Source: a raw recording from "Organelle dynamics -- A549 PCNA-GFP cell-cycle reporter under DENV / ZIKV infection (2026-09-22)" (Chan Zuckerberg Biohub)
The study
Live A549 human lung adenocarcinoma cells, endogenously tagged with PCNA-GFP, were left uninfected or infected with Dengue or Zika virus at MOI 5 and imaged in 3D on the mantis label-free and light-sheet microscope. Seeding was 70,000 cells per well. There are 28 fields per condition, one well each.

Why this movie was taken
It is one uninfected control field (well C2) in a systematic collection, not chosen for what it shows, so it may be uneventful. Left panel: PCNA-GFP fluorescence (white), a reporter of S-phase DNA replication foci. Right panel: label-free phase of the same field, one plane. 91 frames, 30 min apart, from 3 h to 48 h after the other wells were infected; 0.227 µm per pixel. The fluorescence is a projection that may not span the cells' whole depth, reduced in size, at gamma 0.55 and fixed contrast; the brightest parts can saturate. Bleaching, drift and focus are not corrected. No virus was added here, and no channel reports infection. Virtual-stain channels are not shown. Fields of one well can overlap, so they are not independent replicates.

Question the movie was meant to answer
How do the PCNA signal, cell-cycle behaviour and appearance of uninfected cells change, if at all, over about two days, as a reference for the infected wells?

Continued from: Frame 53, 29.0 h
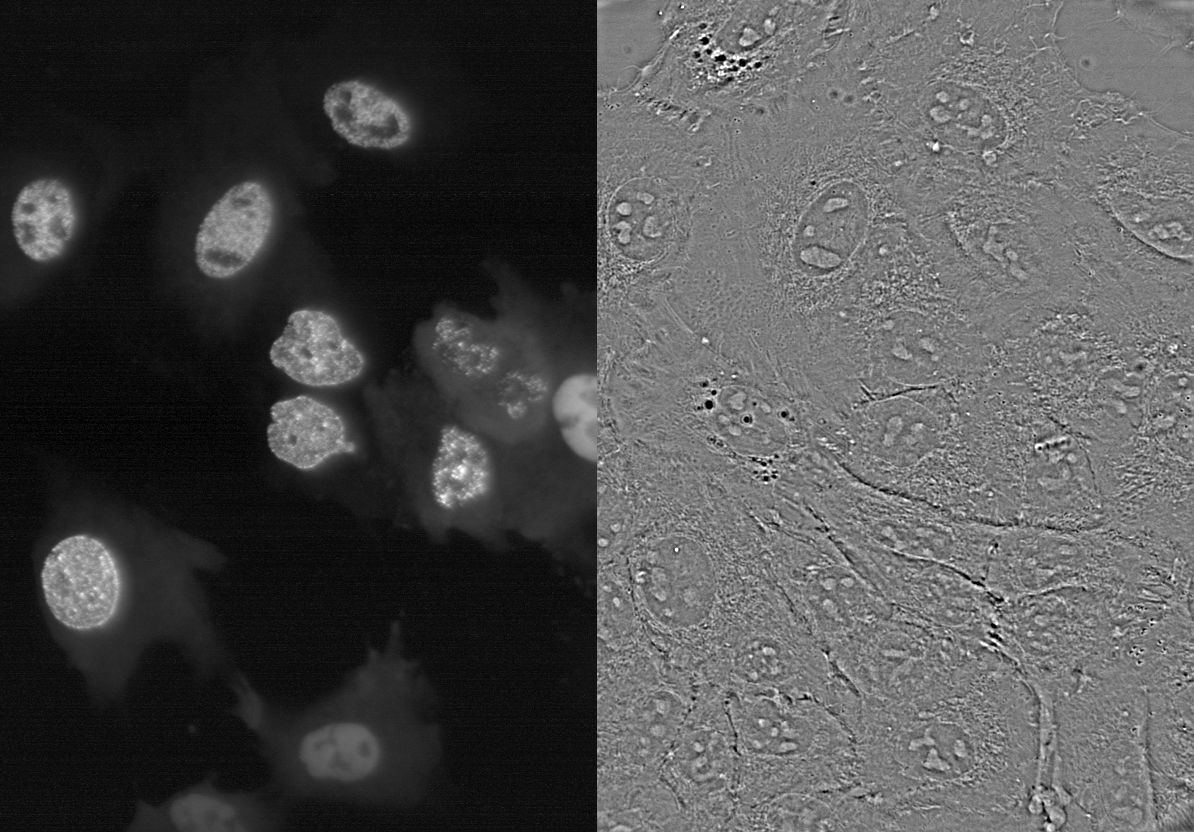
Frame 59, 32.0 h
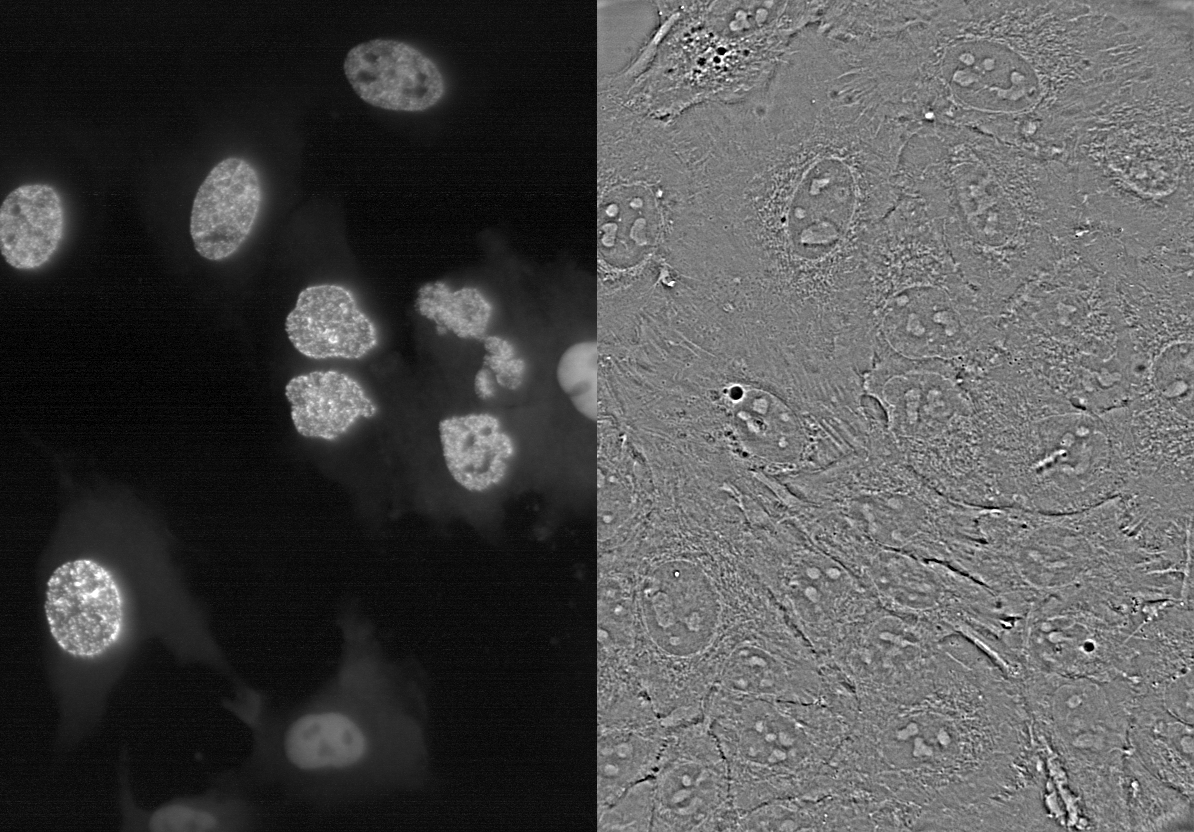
The PCNA-tagged cells are moving through S phase at different stages, and none divides. The lower long-smooth cell is furthest along: its even foci and rim give way from 31.0 h to fewer, brighter clusters, with darker nucleoplasm between them by 32.0 h. It is passing from mid toward late S, at least 10.5 h after entry. The two lobed central nuclei entered S at about the same time but still hold dense foci with a brightening rim, nearer mid S, so S-phase pace varies between cells.

The daughter with two nuclear bodies regains its PCNA. At 29.0 h only foci stood out against cytoplasmic signal, but by 31.0 h both bodies had filled and the cytoplasm had dimmed. Restored import fits envelope repair, though the bodies remain misshapen and touching. Its sister's coarse clumps even into fine grain around nucleoli, probably as more origins fire.

The upper long-smooth nucleus and the two edge-cell daughters stay finely granular. The lowest cell's daughters have no foci 10.5 h after their birth, longer than the G1 of the other daughters, and the side nucleus has had none for 11.5 h, suggesting G2 delay or arrest.

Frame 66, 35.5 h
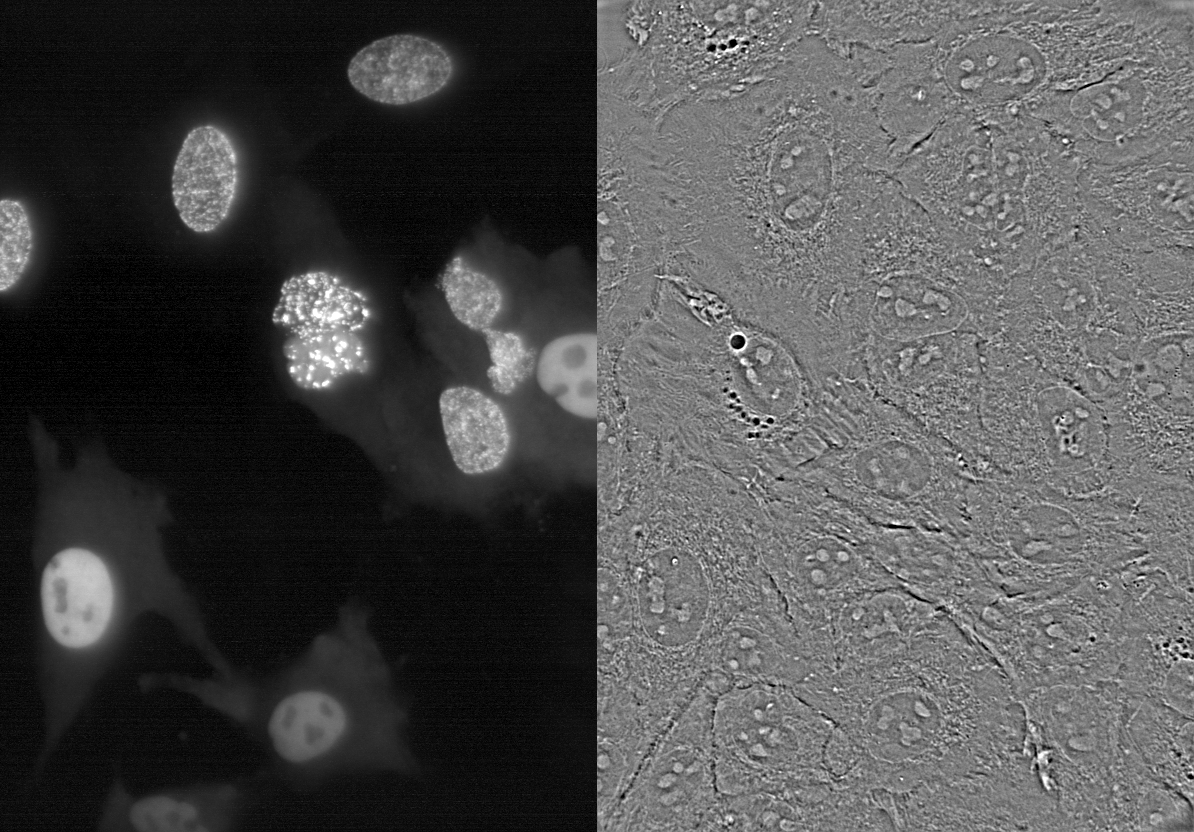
The lower long-smooth cell, which entered S at about 21.5 h, finishes replication. Its late foci are large and clustered at 33.0 h, reduced to a few bright points by 34.0 h, and gone by 34.5 h, leaving even PCNA around nucleoli. S thus lasted roughly 12.5 to 13 h, and the cell is now in G2. Its cytoplasm still holds PCNA, so I leaned too heavily on cytoplasmic signal as evidence for G1.

The lobed central nuclei press together and pass from mid to late S. The lower one leads, with sparse, large foci by 35.5 h while its sister's remain numerous, so even sisters finish out of step. The upper long-smooth nucleus develops a beaded rim, suggesting mid S. The two-bodied daughter and its sister remain finely granular.

Two PCNA-dark cells divide: one rounds up at 32.5 h and is split by a cleft at 33.0 h, and another contracts at 34.0 h, is two cells at 34.5 h and then re-spreads. The side nucleus, focus-free for 15 h, still looks stalled. The lowest cell's daughters, focus-free for 14 h, keep steady nuclear PCNA while the better-visible nucleus grows, which fits a long G1 better than arrest.

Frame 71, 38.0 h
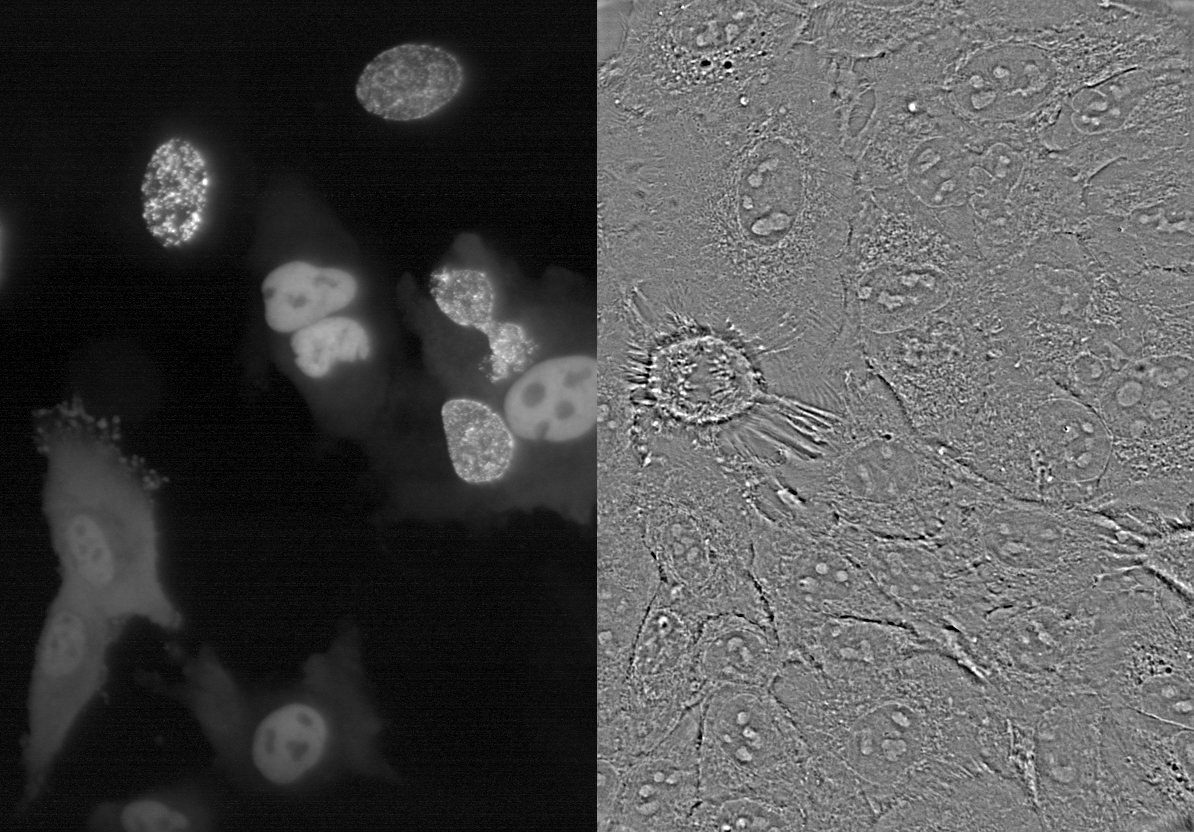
The lower long-smooth cell goes from G2 through mitosis, giving its slow start a normal ending. Its nucleus is intact at 36.0 h; by 36.5 h the cell is rounded with PCNA throughout it, and by 37.0 h it has split in two. G2 therefore lasted about 2 h or less. The daughters flatten by 37.5 h, one with a beaded margin that is probably cortical blebbing during respreading. By 38.0 h their small oval nuclei only slightly exceed the cytoplasm in PCNA, as expected while import is just restarting.

The two lobed nuclei finish S about an hour apart: the lower loses its foci by 36.0 h, the upper nearly all by 37.0 h. S lasted about 15 and 15.5 h, so misshapen nuclei can complete replication.

The upper long-smooth nucleus coarsens its foci toward late S; an edge daughter gains a rim, suggesting mid S. A PCNA-dark cell rounds up on retraction fibres at 38.0 h, probably in mitosis, and shows a faint glow there, only a few percent of a tagged mitotic cell's signal: weak tag expression or autofluorescence. The side nucleus and the lowest cell's daughters remain focus-free.

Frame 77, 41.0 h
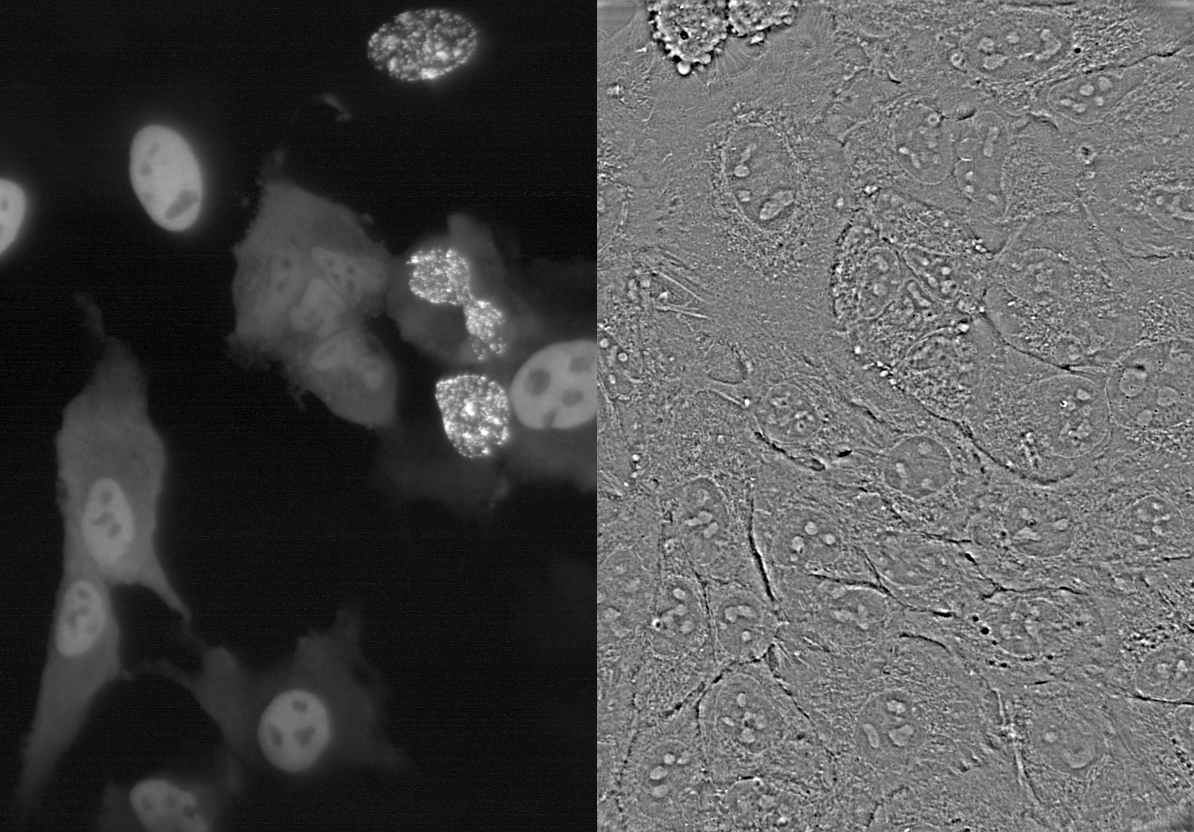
The two cells with lobed central nuclei complete a full cycle despite their abnormal shape. Both round up by 38.5 h with PCNA throughout, and each has split in two by 39.0 h. G2 lasted about 1.5 and 2.5 h, and the whole cycle since their birth at 15.0 h about 24 h, mostly S. They finished S an hour apart yet entered mitosis within the same half hour. The four daughters respread, blebbing, by 39.5 h; by 41.0 h their nuclei exceed the cytoplasm only slightly in PCNA, as import restarts. At least one looks folded, so the shape defect may recur.

The upper long-smooth nucleus loses its large late foci between 39.0 and 39.5 h, after about 13.5 h of S, and the edge daughter at the field's margin by 41.0 h; both are now in G2. The topmost nucleus, the other edge daughter, coarsens toward late S, as do the two-bodied daughter and its sister, its bodies staying in step.

The lower long-smooth cell's daughters refill their nuclei without foci, consistent with G1. Among PCNA-dark cells, the one rounded at 38.0 h re-spreads as two patches by 38.5 to 39.0 h, and the droplet-filled cell that was first a blebbing sphere beyond the edge becomes a rounded doublet at 41.0 h, probably dividing. The side nucleus, focus-free for 20.5 h, remains stalled; the lowest cell's daughters also still lack foci.

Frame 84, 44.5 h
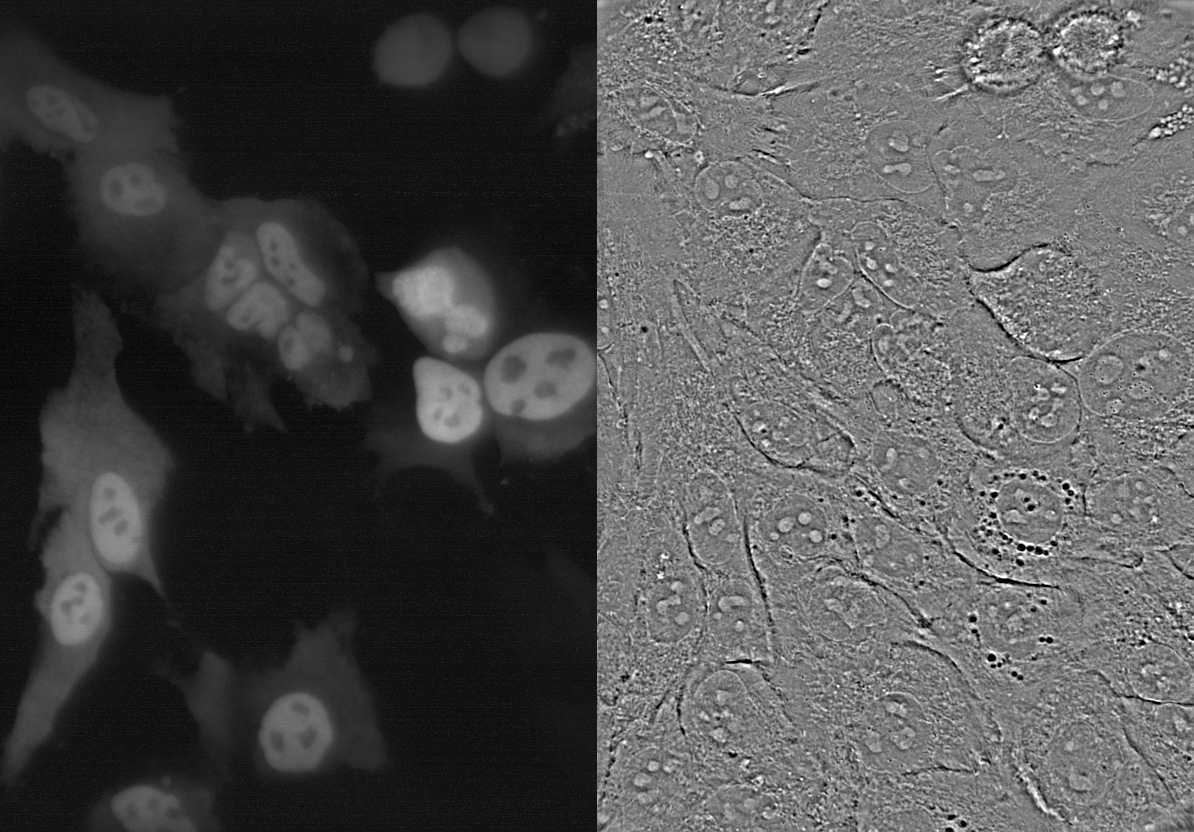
The last tagged S-phase cells finish replication, and two upper cells divide. The upper long-smooth cell, in G2 since 39.5 h, keeps an intact nucleus through 42.0 h, fills with PCNA at 42.5 h as its envelope breaks down, and is two rounded daughters by 43.0 h: G2 of about 3 h. They flatten by 43.5 h and slowly refill their nuclei with PCNA. The topmost cell clears its last late foci by 42.5 h, about 15 h after entering S; PCNA fills the cell at 44.0 h and two daughters follow at 44.5 h, so its G2 was only about 1 to 2 h.

The two-bodied daughter and its sister clear their foci by 43.0 h, after about 14 h of S, and a third small body now sits beside the former's pair. By 44.5 h that cell has contracted, with blurred nuclear borders and brighter cytoplasm: probably mitotic entry, though its earlier leakage leaves another envelope rupture possible.

Among the lobed cells' four daughters, one nucleus stays misshapen beside a small PCNA-positive body, probably a micronucleus, supporting an inherited defect. A PCNA-dark cell gains perinuclear droplets, perhaps lipid, without virus. The lower long-smooth cell's daughters, the lowest cell's daughters and the side nucleus remain focus-free.

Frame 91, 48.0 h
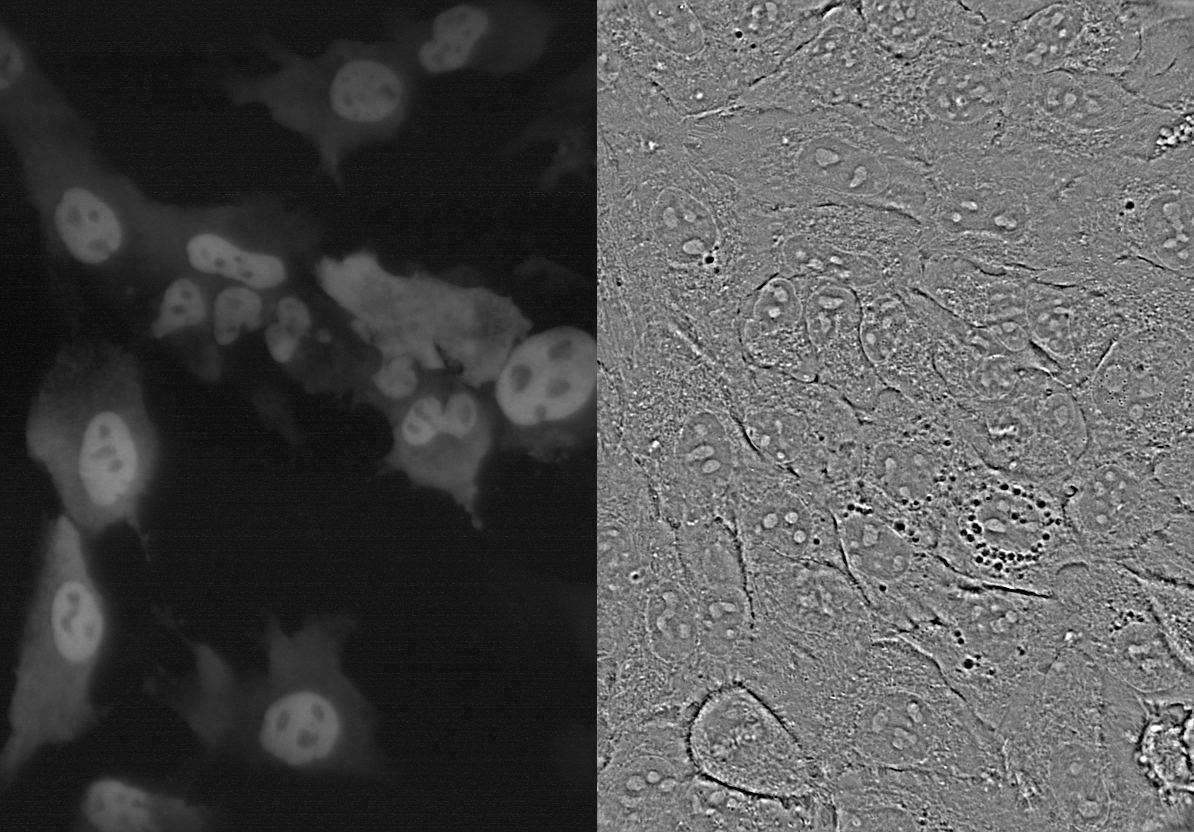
The last two cells leaving G2 divide, ending this wave. The two-bodied daughter's blurred nuclei were mitotic entry, not rupture: it is a paired, rounded cell by 45.0 h and two blebbing halves by 45.5 h. Its sister keeps an intact nucleus at 45.0 h but is rounded with PCNA throughout by 45.5 h, then respreads, blebbing, by 46.0 h. Their cycles lasted about 24 to 25 h.

The outcomes differ. The sister's progeny concentrate PCNA in nuclei by 47.0 h, but one nucleus is small and the other bilobed, so shape defects recur. In the two-bodied cell's progeny, PCNA remains spread through the cell at 48.0 h, although phase suggests nuclei with nucleoli there. Slow import or leaky envelopes would explain this, consistent with that lineage's earlier leakage.

The topmost daughters flatten and refill oval nuclei, and the micronucleus persists. No tagged nucleus shows clear foci. Most belong to newly divided cells; the side nucleus has been without foci for 27.5 h and the lowest cell's daughters for their whole 26.5 h, about as long as other lineages took for a full cycle. One PCNA-dark cell is rounded at the field's margin from 47.5 h and another pulls in its borders at 48.0 h, probably entering mitosis, so cycling continues without virus.

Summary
PCNA clamps DNA at replication forks, so its pattern reports cycle position: smooth in G1 and G2, fine then rim then sparse coarse foci through S, and cell-wide once the envelope breaks down. At 3 h four unsynchronised cells in full view were replicating. They finished S by 12.0–17.0 h and divided between 15.0 and 21.5 h. Most daughters re-entered S at about 21–29 h and divided again at 39–46 h. In the cells followed, G1 was roughly 6–8.5 h after division, S about 12.5–15.5 h, G2 about 1–3.5 h, and completed cycles about 24–25.5 h. For comparison, S averaged 7.2 h and G2 2.2 h in HeLa cells followed with a PCNA chromobody (PMC3447815). Two cells that were smooth at 3 h stayed so for more than 18 h and about 23 h, then replicated and divided normally. The monolayer filled its open edge and became crowded.

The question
The movie answers this partly. Uninfected tagged cells keep cycling through two rounds of division: dense foci at 3.0 h, late foci and mitosis at 14.5 h, renewed S phase at 29.0 h, mixed S, G2 and G1 at 38.0 h, and mostly newly divided, focus-free cells at 48.0 h. The lack of foci and lower nuclear PCNA at the end therefore need not mean withdrawal from the cycle, and reflect the few lineages in this field: two other fields of the same well still hold focus-bearing nuclei at 48 h. The cells remain spread, with increasing crowding, and no clear death of a tracked cell was seen; even the blebbing sphere beyond the edge at 3 h later spread and probably divided at 41.0 h. Bleaching, projection depth and saturation preclude a quantitative PCNA trend. One field with few related lineages cannot set population rates, and infected wells were not compared.

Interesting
1. Misshapen nuclei recur in related cells: lobed daughters after 15.0 h, two bodies by 24.0 h that lose and regain PCNA at 26.5–31 h, a micronucleus at 44.5 h, and cell-wide PCNA persisting at 48.0 h. Segregation errors or weak envelopes could explain this. The shapes are clear, the cause is not. A chromatin marker, lamin staining and an import reporter would separate these.

2. Some cells stop showing foci. The side nucleus, about 25 µm long and as large as its neighbours' G2 nuclei, has none from 20.5 to 48.0 h, suggesting G2 arrest; its foci faded without the usual coarse late-S stage, so incomplete replication is possible. The lowest cell's daughters stay smooth after 21.5 h; the better-visible nucleus roughly doubles in projected area while its PCNA holds steady, which fits a long G1 better than quiescence, where tagged PCNA declined gradually in other, non-transformed cells (PMC5464964). The persistence is fairly certain, the phases less so. DNA content, p21, cyclin B1 and a CDK2 sensor would test this.

3. Many cells lack clear PCNA yet divide repeatedly, as at 7.0, 27.5, 33.0 and 34.5 h. Rounded up, some give a trace glow, a few percent of a tagged cell's. An untagged or weakly expressing subpopulation is likely, and would bias counts. Genotyping plus total-PCNA immunostaining and EdU would show whether these cells lack the tag or the protein.

